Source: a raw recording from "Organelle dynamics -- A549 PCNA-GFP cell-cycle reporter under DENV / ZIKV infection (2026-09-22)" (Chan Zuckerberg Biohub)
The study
Live A549 human lung adenocarcinoma cells, endogenously tagged with PCNA-GFP, were left uninfected or infected with dengue or Zika virus at MOI 5 (70,000 cells seeded per well) and imaged in 3D on the mantis correlative label-free and light-sheet microscope. PCNA-GFP is a cell-cycle reporter that marks DNA replication foci in S phase.

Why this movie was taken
It is one of 28 dengue fields in a collection that also has 28 uninfected (C2) and 28 Zika (C4) fields, made to record the reporter and label-free cell appearance under infection. It was not chosen for what it shows. Left: PCNA-GFP fluorescence (white), an archive projection that may not span the cells' whole depth, shown with gamma 0.55; the brightest parts can saturate. Right: reconstructed phase of the same field, one plane. There are 91 frames, 30 min apart, from 3 h to 48 h after infection; 0.227 µm per pixel. Virus was added before filming began. No channel shows which cells are infected. Bleaching, drift and focus are uncorrected. Fields of one well may overlap, so they are not independent replicates.

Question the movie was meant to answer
None is stated for this field; a neutral one is whether, when and how PCNA-GFP signal, cell division, cell shape and cell number change over time in a dengue-exposed well.

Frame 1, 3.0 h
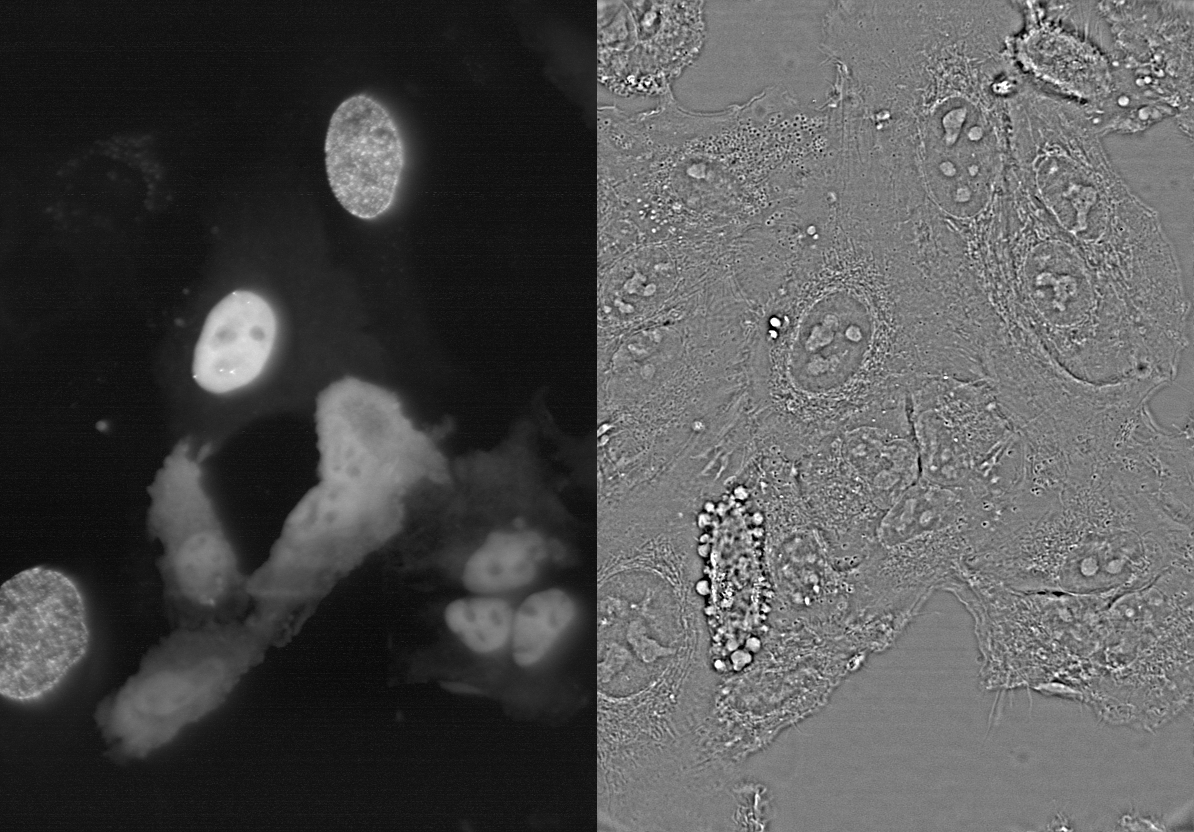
These are A549 lung epithelial cells, spread as a thin, incomplete sheet with open substrate beside them. PCNA is the sliding clamp that holds DNA polymerases on DNA. It is diffuse in the nucleus in G1 and G2, gathers into foci at replication sites in S phase, and spreads through the cell when the nuclear envelope breaks down in mitosis. Dengue copies its RNA on ER-derived membranes in the cytoplasm, so the reporter reads the host's cycle rather than the virus. At 3 h, entry and early translation are probably under way, but nothing here shows which cells are infected.

The cells are unsynchronised. Two nuclei are filled with fine PCNA foci, fitting early to mid S phase; a brighter one has only a few intense spots, suggesting late S. Three neighbouring nuclei hold smooth PCNA that spares the nucleoli, so they are in G1 or G2. Several elongated cells carry PCNA throughout the cytoplasm with little nuclear enrichment, although they are spread and not mitotic; recent division, stress or altered nuclear retention could explain this. Many cells with clear nuclei and nucleoli in phase have almost no signal, through low expression, lack of the tag or quiescence. One contracted cell is covered in blebs; it could be stressed, strongly contractile or dying, and one frame cannot tell these apart. It is too early to blame dengue with confidence.

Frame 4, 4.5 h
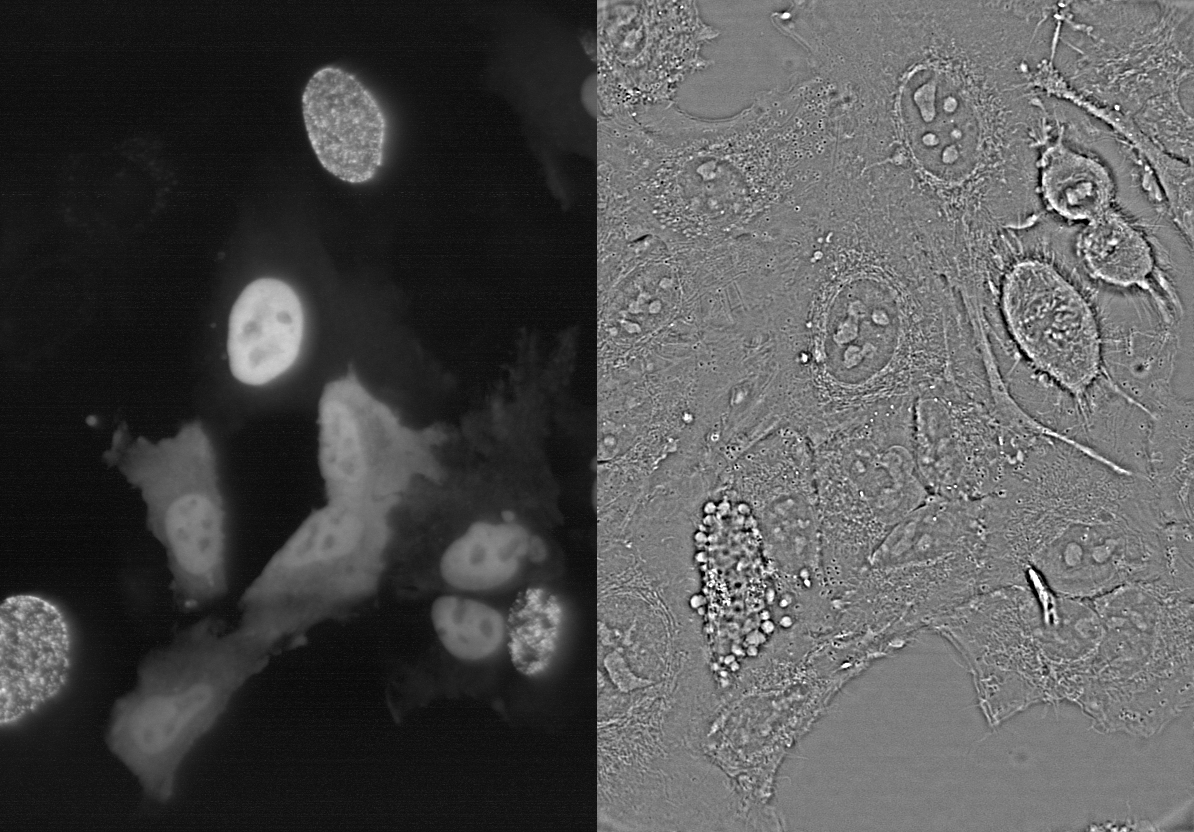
Separate cells crossed both ends of S phase. The brightest nucleus finished replicating: its few late spots dwindled by 3.5 h and were gone by 4.0 h, leaving smooth PCNA outside the nucleoli, as expected when clamps unload and the cell enters G2. One of the three smooth, clustered nuclei abruptly gained patchy foci by 4.0 h and kept them. It probably left G1 for S, although PCNA recruited to DNA repair could look similar. The two nuclei already in S phase still hold foci.

In the elongated cells, PCNA has become somewhat more nuclear, with clearer nucleolar gaps. This favours gradual import, perhaps after a recent division, over lasting loss of nuclear retention.

Near the sheet's edge, flat cells with no detectable PCNA drew in between 4.0 and 4.5 h, leaving retraction fibres. Two are compact and touching; without a visible metaphase, division cannot be told from stress-induced contraction. None of this identifies infected cells.

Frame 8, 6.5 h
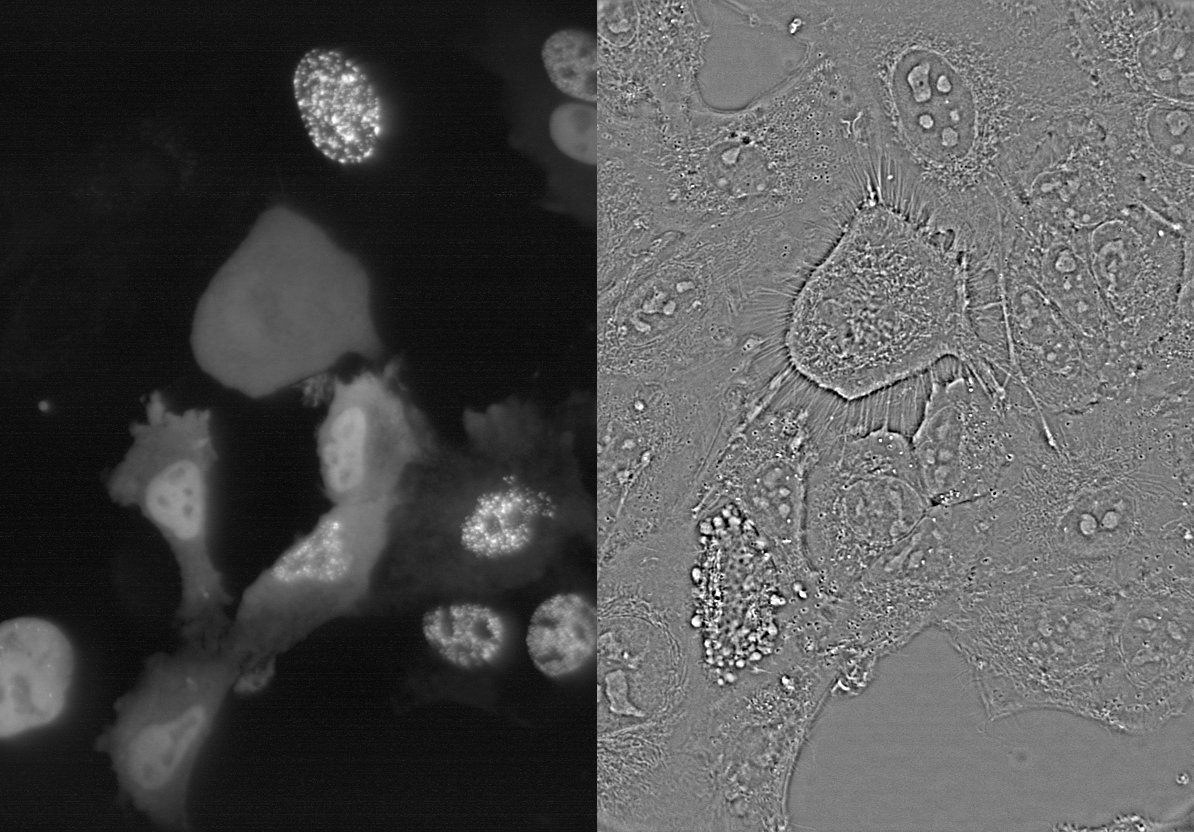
The reporter-bright cell has entered mitosis, confirming its earlier G2 call. Between 6.0 and 6.5 h its nuclear PCNA spread through the cell, as expected when the envelope breaks down, while the cell contracted on retraction fibres. G2 lasted roughly 2 to 2.5 h.

Other cells fired origins abruptly: one clustered nucleus gained PCNA foci by 6.0 h, then its lobed neighbour and an elongated cell by 6.5 h. The lobed nucleus also loads PCNA in its small side buds, which probably replicate along with it. The elongated cell was therefore in G1, which weakens the stress explanation.

Foci coarsened in the upper S-phase nucleus, suggesting progress through S. The large nucleus at the field's edge went further, becoming nearly smooth by 6.5 h, so it is finishing S.

The contracted unlabelled cells had respread by 5.5 h, the larger one after passing through small, blebbing, paired bodies. Division now fits better than stress. Cycling continues, with no visible dengue-related arrest.

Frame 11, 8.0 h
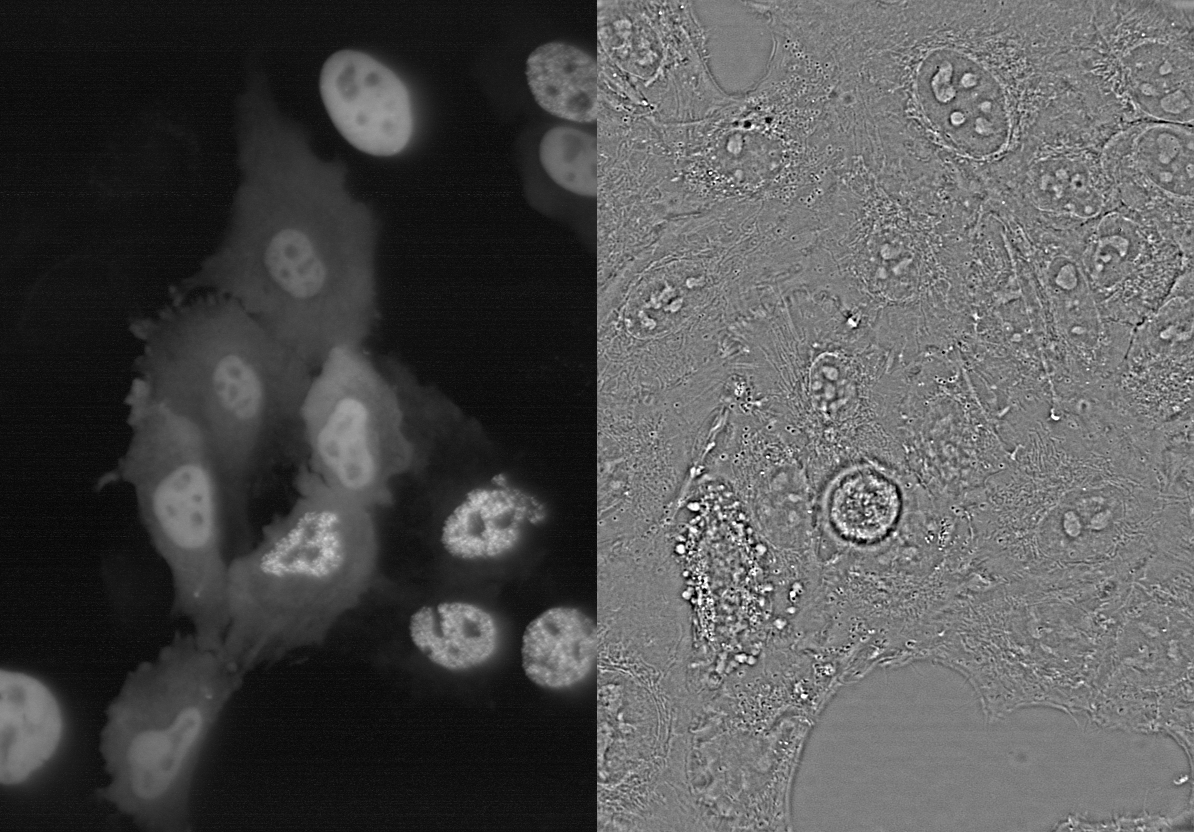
The reporter-bright cell completed mitosis, so its chromosomes evidently satisfied the spindle checkpoint. By 7.0 h it had become two blebbing daughters, the cortical blebbing common around cytokinesis. By 7.5 h both had respread and regained nuclear PCNA around nucleoli, showing that import through re-formed envelopes had begun. Envelope loss to rebuilt nuclei took about 1 to 1.5 h. Considerable PCNA remains in their cytoplasm, much as in the elongated cells, strengthening the idea that those had recently divided.

The upper S-phase nucleus ended replication quickly: its many coarse foci at 7.0 h fell to a few, mostly peripheral spots at 7.5 h and none at 8.0 h. The last heterochromatin was probably copied and its clamps unloaded, placing it in G2. The large edge nucleus is also smooth now, while the elongated cell's foci have become denser as S phase proceeds.

An unlabelled cell between the elongated cells rounded up by 7.5 h, probably entering mitosis, though death is possible.

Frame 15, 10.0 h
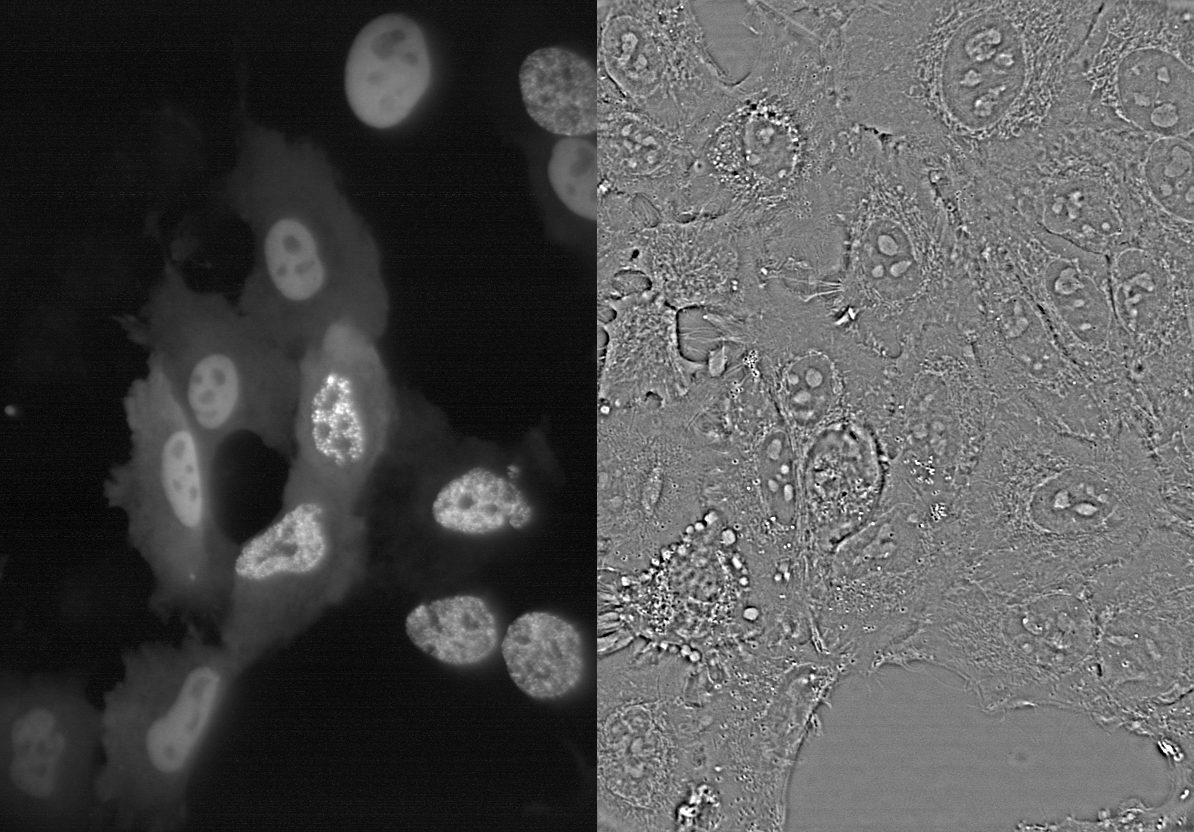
The large edge cell divided, supporting the earlier call that it had finished S phase. Its nuclear PCNA gave way to dim, diffuse signal by 8.5 h as the cell contracted on retraction fibres; it was blebbing at 9.0 h, and by 10.0 h a spread cell there had a nucleus re-importing PCNA. From smooth nucleus to envelope loss took no more than about 2 h.

The smooth cell touching the replicating elongated cell entered S phase between 9.5 and 10.0 h. Bright foci replaced its even nuclear PCNA, whose background fell, as expected when free clamps load onto many new forks. The other replicating nuclei still hold foci, while the upper nucleus remains smooth, consistent with continuing G2.

Unlabelled cells are dividing too. One near the upper edge shows a plate-like bar at 9.0 h, suggesting metaphase or anaphase. Another at the opposite edge from the clustered nuclei contracted on retraction fibres at 9.5 h and was two respreading bodies by 10.0 h. The round unlabelled cell stayed round through 9.0 h, then flattened among its neighbours without visible daughters, so mitosis is not yet shown there. Cycling shows no field-wide arrest.

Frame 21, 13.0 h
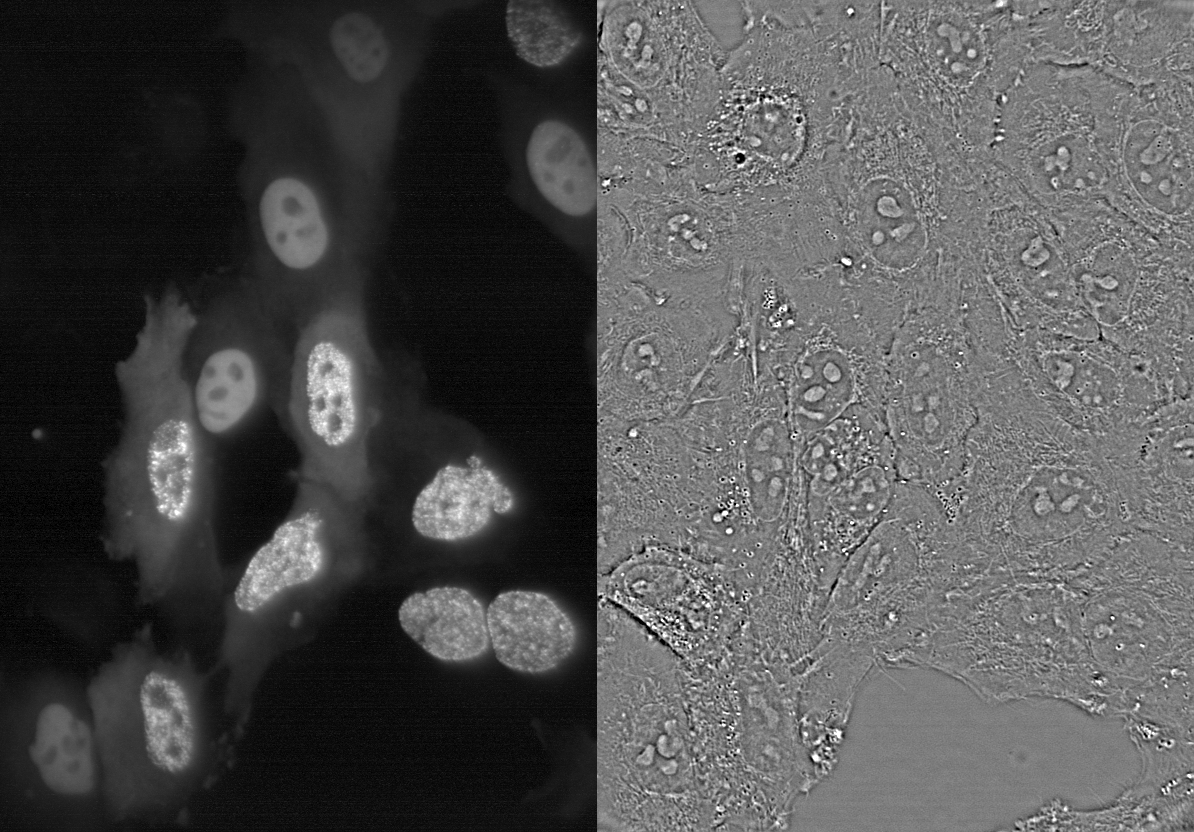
The upper cell has divided, confirming its G2 call. Between 10.5 and 11.0 h its nuclear PCNA spread through the cell as it contracted on retraction fibres, about 2.5 to 3.5 h after its last foci vanished. It rounded up at 11.5 h, and by 12.0 h a respread cell there had a dim, re-forming nucleus and much cytoplasmic PCNA.

Two more smooth, elongated cells left G1: the lowest gained PCNA foci by 12.0 h, the leftmost by 13.0 h. Each switched within one frame, probably as many origins fired together. Nuclei already replicating keep their foci, so S phase lasts many hours.

Where the unlabelled round cell flattened, two nuclei now lie side by side, reviving division as an explanation, though a binucleate cell is possible. The bleb-covered mass gave way between 12.5 and 13.0 h to a flatter cell with a nucleus; it either respread, weakening the death call, or detached. Cycling still shows no dengue-related arrest.

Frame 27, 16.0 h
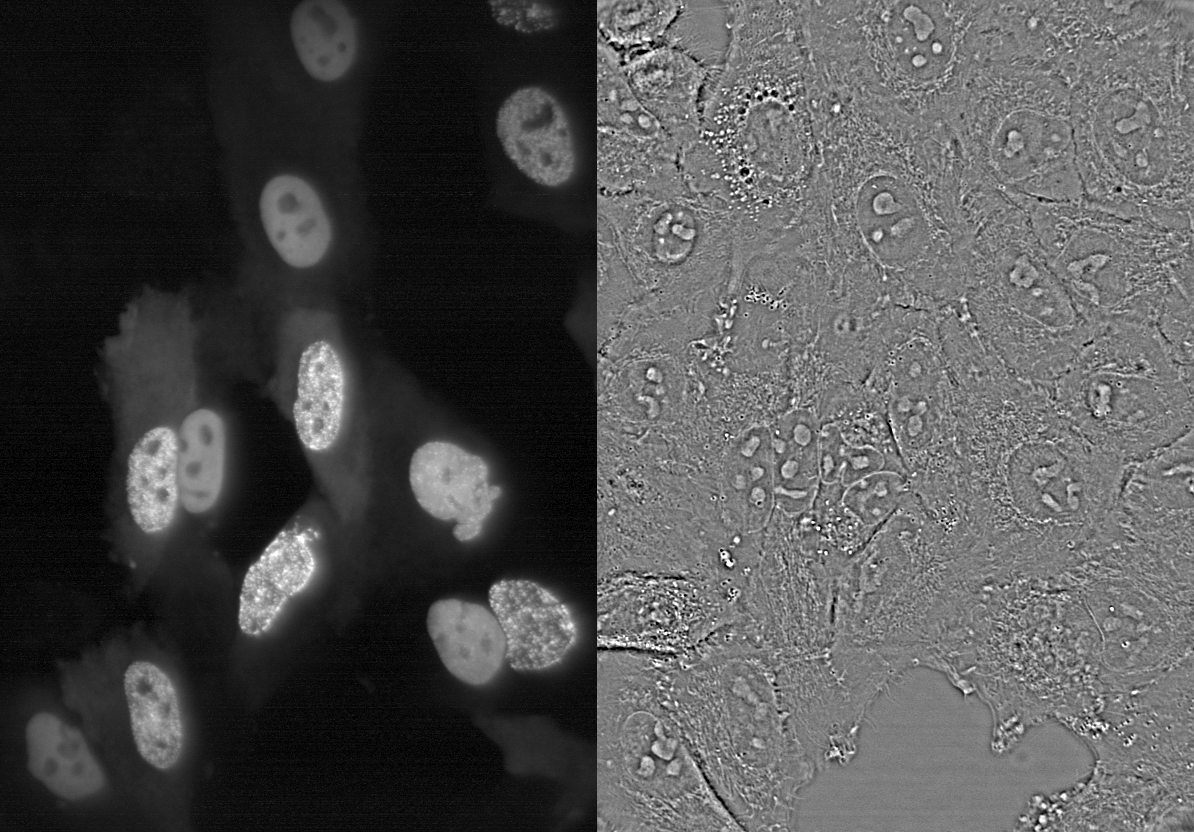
The first of the clustered cells appear to be finishing S phase, probably unloading PCNA as their last forks terminate. One of the touching nuclei lost nearly all its fine foci by 13.5 to 14.0 h and stayed smooth, fitting G2. The lobed nucleus faded between 15.0 and 16.0 h, its buds in step; if replication has really ended, its S phase lasted about 9 h from foci at 6.5 h. The other touching nucleus keeps fewer, coarser spots, consistent with late S.

Another smooth nucleus, near the field's edge, gained patchy PCNA foci by 13.5 h, probably leaving G1. The elongated cells are still replicating, and the smooth cell beside the leftmost one has not started.

The bleb-covered cell turned granular at 13.5 and again at 14.5 h, flattening between. Repeated contraction and respreading, or ruffling crossing the phase plane, fits better than death or detachment.

Dengue RNA synthesis is probably under way in infected cells, yet S-phase entry and completion continue.

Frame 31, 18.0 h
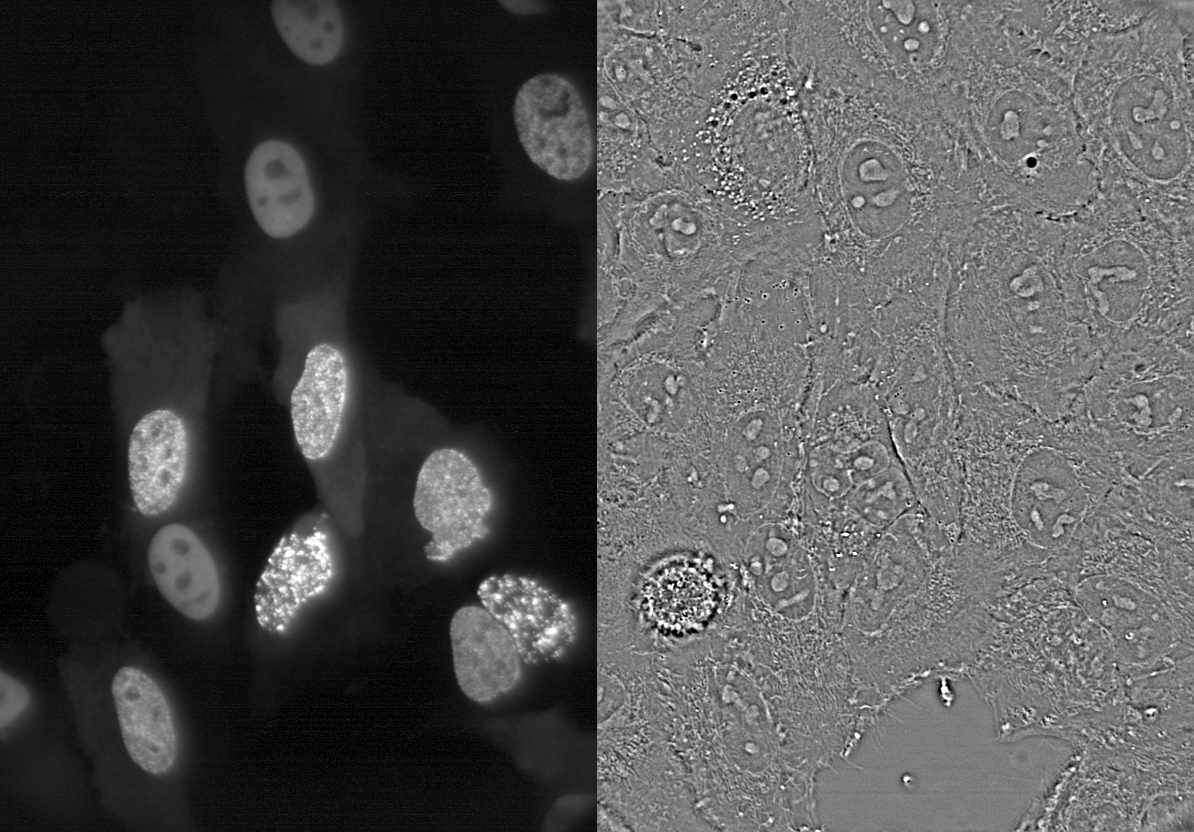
Replication is moving toward its late programme in the most advanced S-phase cells. The first elongated cell, with foci since 6.5 h, exchanged many fine PCNA foci for fewer, larger, intense clumps between 17.0 and 18.0 h. The late-S clustered nucleus coarsened similarly, probably as forks concentrate in late-replicating heterochromatin. The other elongated cells keep finer foci, fitting their later starts.

The lobed nucleus, smooth from 15.5 to 17.5 h, is finely speckled again by 18.0 h, buds included, and its smooth clustered neighbour has become mottled. Both G2 calls are therefore uncertain: residual replication, PCNA loading at repair sites, or a focus change could explain this.

The bleb-covered cell, stretched out and blebbing at 16.5 to 17.0 h, rounded up at the field's edge by 17.5 h, with faint PCNA throughout and no visible nucleus or metaphase plate. Mitosis and death both remain possible. The smooth nucleus beside the leftmost elongated cell slid past its neighbour but has not entered S phase.

